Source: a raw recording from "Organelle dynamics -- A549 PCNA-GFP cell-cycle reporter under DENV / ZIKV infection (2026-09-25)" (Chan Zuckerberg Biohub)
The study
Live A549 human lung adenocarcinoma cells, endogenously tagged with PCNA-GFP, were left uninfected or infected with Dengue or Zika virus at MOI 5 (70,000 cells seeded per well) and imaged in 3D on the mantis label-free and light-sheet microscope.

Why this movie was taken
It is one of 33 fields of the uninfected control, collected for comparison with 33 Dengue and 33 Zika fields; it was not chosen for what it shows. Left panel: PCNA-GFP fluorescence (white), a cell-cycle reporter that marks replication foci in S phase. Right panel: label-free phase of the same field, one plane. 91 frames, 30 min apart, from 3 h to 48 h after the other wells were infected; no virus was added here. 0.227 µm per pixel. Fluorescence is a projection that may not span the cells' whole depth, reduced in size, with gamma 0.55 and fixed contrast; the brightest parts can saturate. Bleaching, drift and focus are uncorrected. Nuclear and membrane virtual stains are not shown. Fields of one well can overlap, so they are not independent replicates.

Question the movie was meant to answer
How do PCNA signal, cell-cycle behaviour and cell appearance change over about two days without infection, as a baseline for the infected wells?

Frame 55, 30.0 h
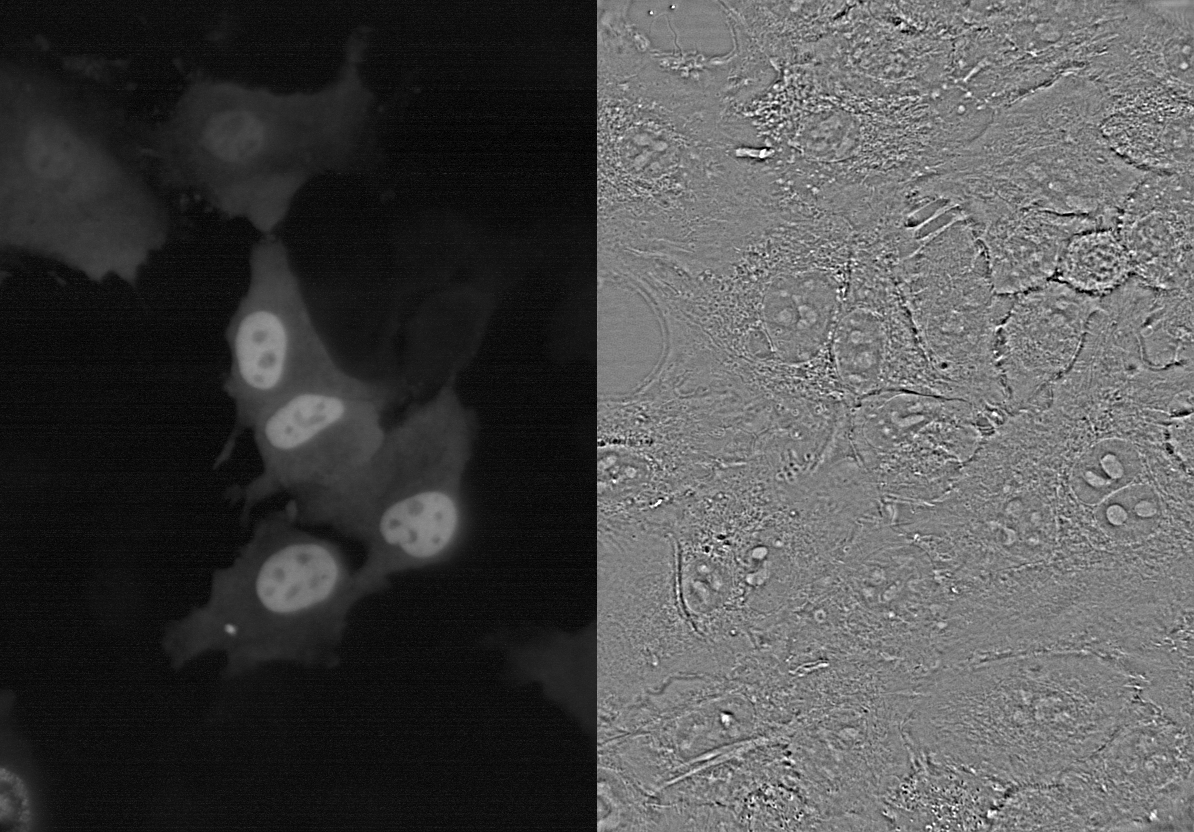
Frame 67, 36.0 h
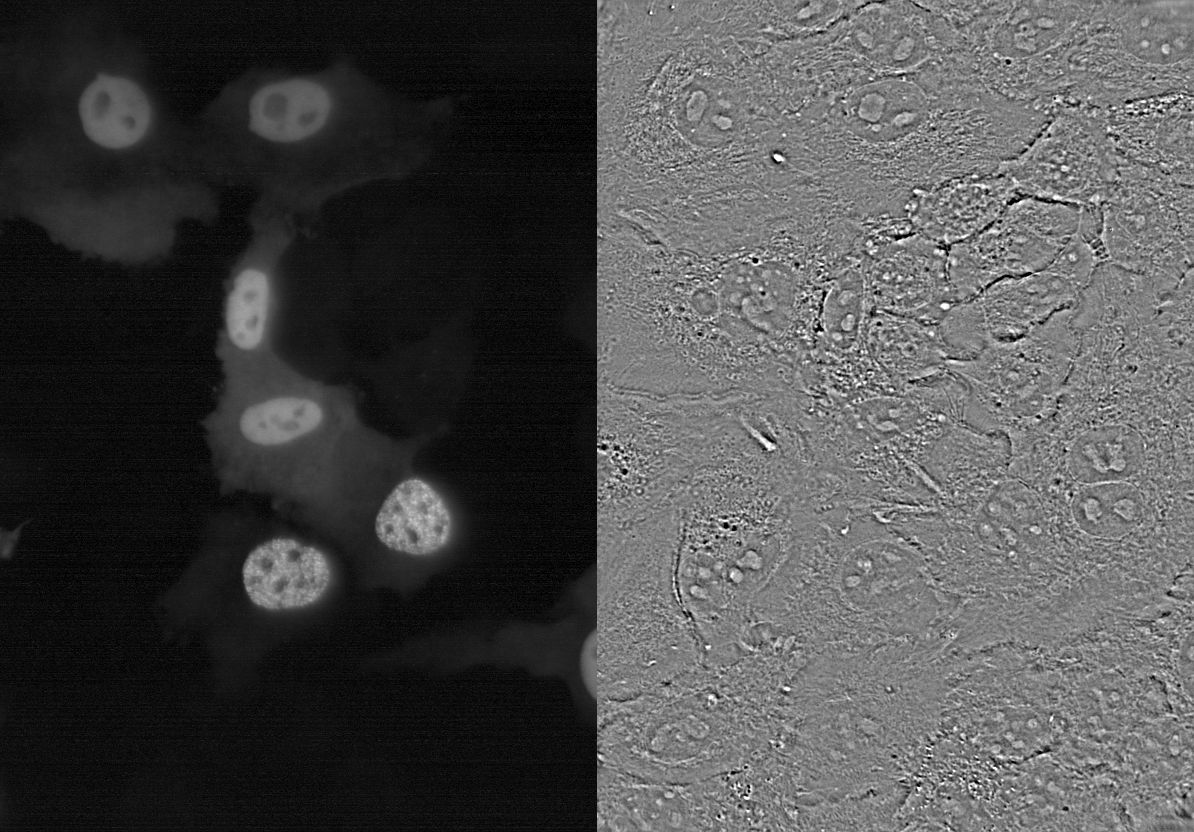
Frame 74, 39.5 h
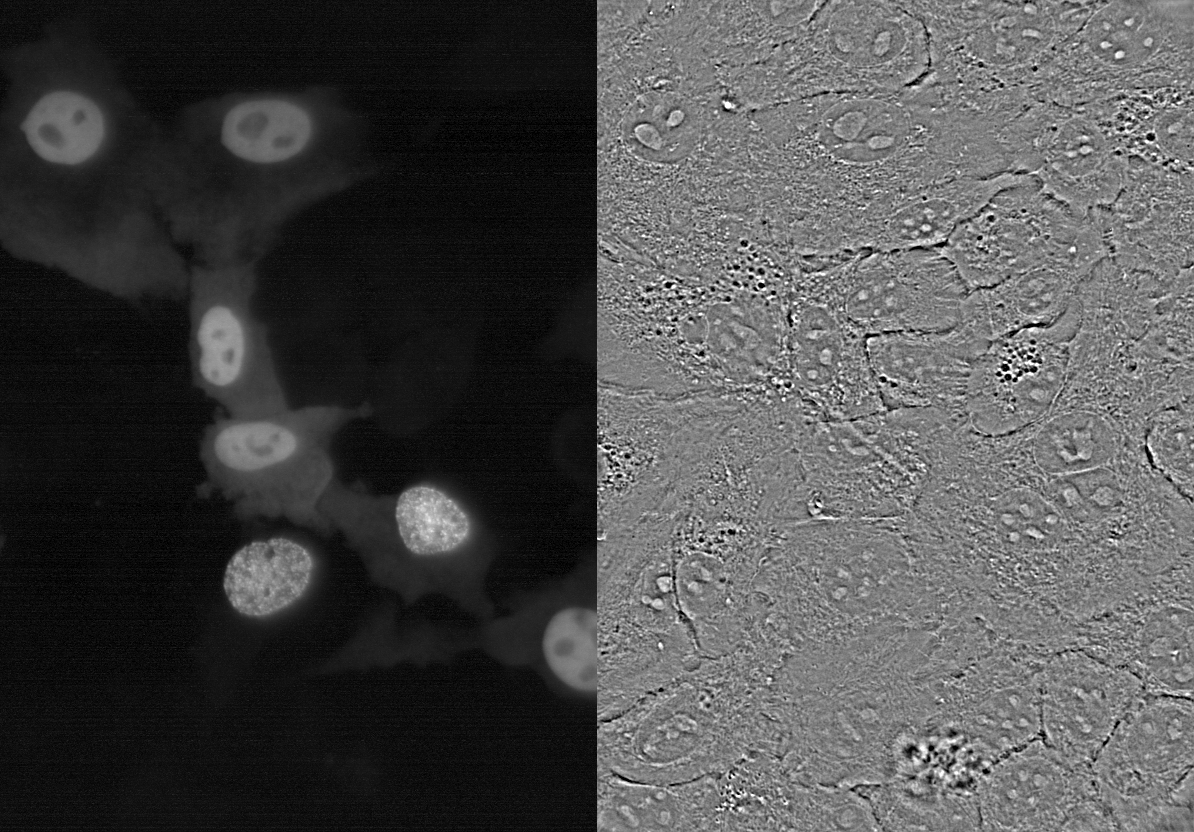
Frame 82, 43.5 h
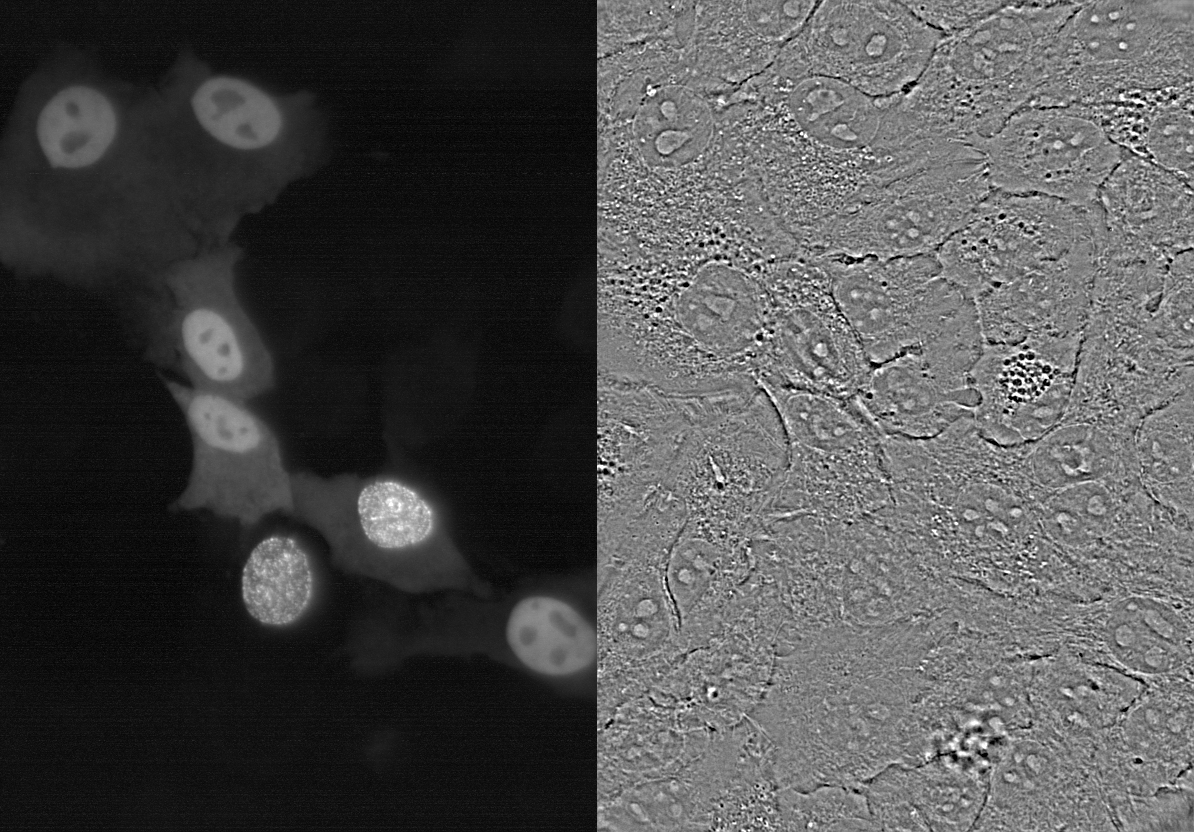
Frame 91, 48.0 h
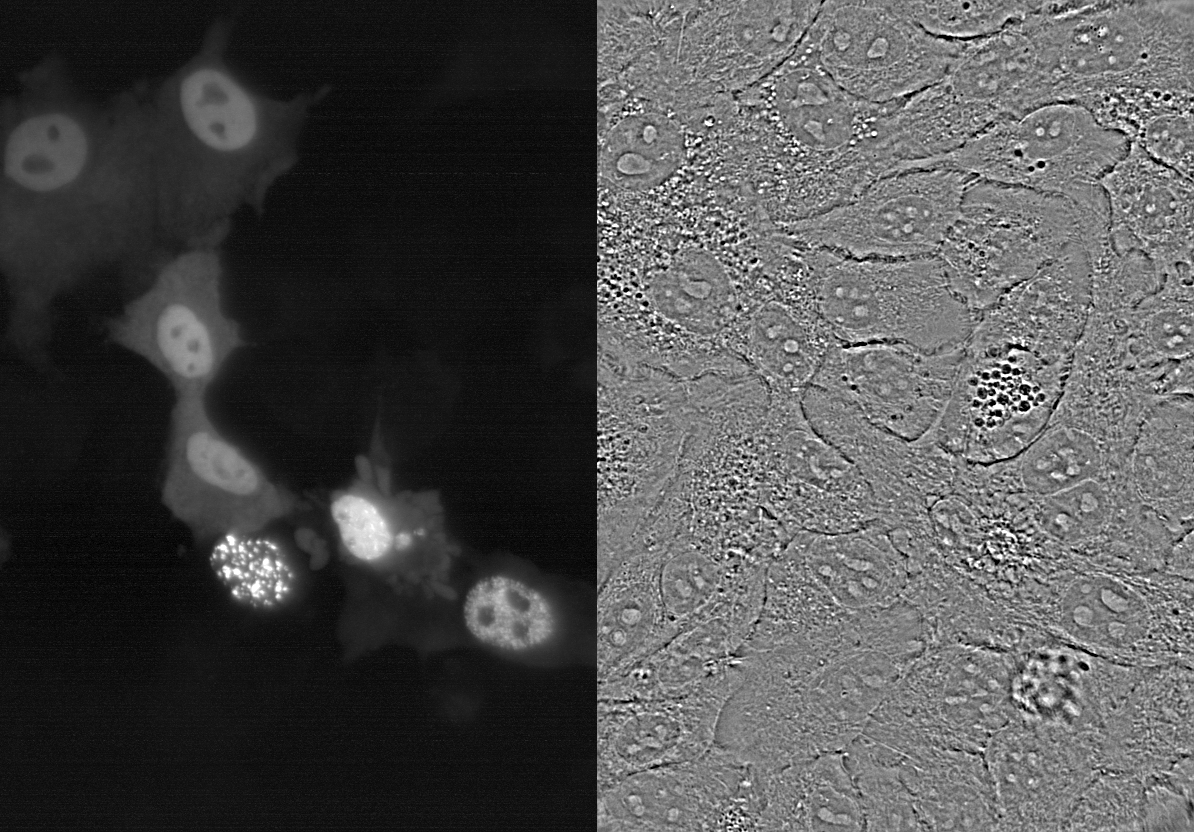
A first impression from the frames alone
The cell that collapses in late S differs from its sister for hours beforehand: more cytoplasmic PCNA and a smaller nucleus. Seen: from about 39 h the right-hand sister's cytoplasm stays clearly outlined by PCNA-GFP, and looks brighter than at 33.5-36 h. Its surviving sister's cytoplasm is almost dark at the same S stage. The right-hand nucleus is also the smaller of the two. At 48 h this cell has a bright, compact nucleus and a blebbed cytoplasm, while its sister reaches large late-S foci. Inference: the doomed cell may import or retain PCNA less well, or may be retracting and thickening, up to about 9 h before collapse. That would be an early warning of death in an uninfected cell. One cell cannot separate cause from cell geometry.

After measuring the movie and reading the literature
Doomed cell's brighter cytoplasm also seen in dividing cells
One of two sister cells that collapsed while copying its DNA had a brighter cell body for hours beforehand, but two cells elsewhere with similar brightness went on to divide, so the brightness alone does not foretell death; two deaths are too few to say whether it raises the risk.

The test that would settle the claim, volume-normalised PCNA in 3D, cannot be run here, and two deaths are too few to measure a risk. What can be tested is whether the bright cytoplasm is enough to foretell death. It is not: of 16 S-phase cells that did not collapse, three had cytoplasm like the doomed cell's or brighter, and two of these divided.

Seen. The mother divides near 26 h and both daughters enter S at about 31-32 h. The right daughter keeps a sharply outlined cytoplasm while the left fades nearly to nuclear glow: 48 against 11 over frames 75-90. The right nucleus is smaller, about 0.77 of its sister's area, later 0.87. At frame 91 the right cell has lost its foci, its nucleus is compact and its body blebbed. The difference exists already at 33.5-36 h; the right cell's own 2.2-fold rise begins near 40 h.

Mechanism is untested. The nucleus brightens together with the cytoplasm, whole-cell signal rises 1.78-fold, and footprint stays steady while reference nuclei do not rise. That argues against simple retraction and against import failure as the main change. Yet the nucleus-to-cytoplasm ratio did fall, 13.8 to 8.9, over frames 73-85; similar changes occur in two survivors.

Comparison. In 0011 two sisters differ as much (47 against 16) and both divide. In 0050 one cell collapses in S with the same appearance, and its equally bright sister divides.

Against my reading: both collapsing cells belong to the bright group, 2 of 2, against 3-4 of 16 others (post hoc probability about 0.04-0.07, related cells). The right cell's rise exceeds that of every cleanly tracked survivor (largest 1.64). The second dying cell's rise, 1.4-1.5-fold, does not. A raised risk is therefore not excluded.

The projection may not span the whole depth. Cell height could therefore produce part of the sister difference, the apparent rise and the ratios; none is a measured concentration. Glow limits the dim sister's value. Time averaging or display scaling does not explain a sharply outlined cytoplasm in one sister.

Best reading (about 70%, inference): ordinary variation between cells, with a coincident death. Nearest paper opened, PMC5464964, uses tagged endogenous PCNA and finds sister divergence, but in cyclin D1 and G1. Cytosolic PCNA is tied to survival in leukaemic cells. What remains new is descriptive. Limits: one well, possible overlap, 30 min sampling, slight saturation.

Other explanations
1) High or rising cytoplasmic PCNA marks higher risk of collapse, not sufficient alone: about 15%. For and against as (a)-(c) above.
2) Import or retention failure as its cause: about 4%, within rival 1. For: N/C falls over frames 73-85. Against: nucleus brightens too (nuclear sum 1299 to 2226), and N/C is within survivors' range. Late recovery of N/C to 14.7 appears with the 75th percentile but not with the a check measure (cytoplasm stays 55), so it is not used. No transport test is possible.
3) Retraction or thickening: about 10%. Retraction came out negative (footprint steady); thickening cannot be tested in a projection.
4) Collapse is not death: about 5%. One frame only; the matching 0050 cell stays compact for 14 further frames.
5) Display, bleaching, field-wide gain: about 1%. Reference nuclei do not rise.
6) Lack of nuclear growth as precursor: R nearly flat, but the second collapsing cell grew 3,992 to 4,766 px.

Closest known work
Nearest opened: PMC5464964 (passages read): endogenously tagged PCNA as an all-in-one cell-cycle reporter, with sister cells diverging in cyclin D1 and G1 length. Same: reporter type, S-phase reading, sister divergence. Differs: no cytoplasmic PCNA or death prediction in the passages read.
PMC3447815 (passages read): live PCNA chromobody, S sub-phases; no fate prediction.
PMC5069676 (passages read): exported cytosolic PCNA promotes survival in HL-60/AML cells; opposite direction, different system.
PMC6299096 (passages read): sister correlations in division and apoptosis times in HCT116; no PCNA.
Not opened (abstracts): PMC3501000, PMC7377826.
Left as new: only a description of sister differences in cytoplasmic PCNA-GFP in S and of two abrupt S-phase collapses in untreated A549 cells; no predictor is established. No print report found in checks.

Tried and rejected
Tests the claim needs. (i) Volume-normalised cytoplasmic PCNA in the raw 3D stack: cannot be run. (ii) Caspase-3, gammaH2AX: absent. (iii) Surviving S cells at the same level: run, found, against the claim as a sufficient sign. (iv) Does a rise predict collapse: run on 18 cells. With a 75th-percentile ring, both collapsing cells seemed to rise at least 2-fold and no other did (at most 1.6). The second cell's 2.07 came from dark gaps in the ring around a lobed nucleus; with a cytoplasm-only measure it is 1.37 (1.52 with the 90th percentile), so the separation failed. R's own 2.2-fold rise survived.
Rejected measures: fixed-threshold and half-maximum nuclear areas; threshold footprint that grows with brightness; 90th percentile and a check values for L, contaminated by a neighbour; G2 frames in the 0341 track in a check. A check returned nothing and was rerun smaller.

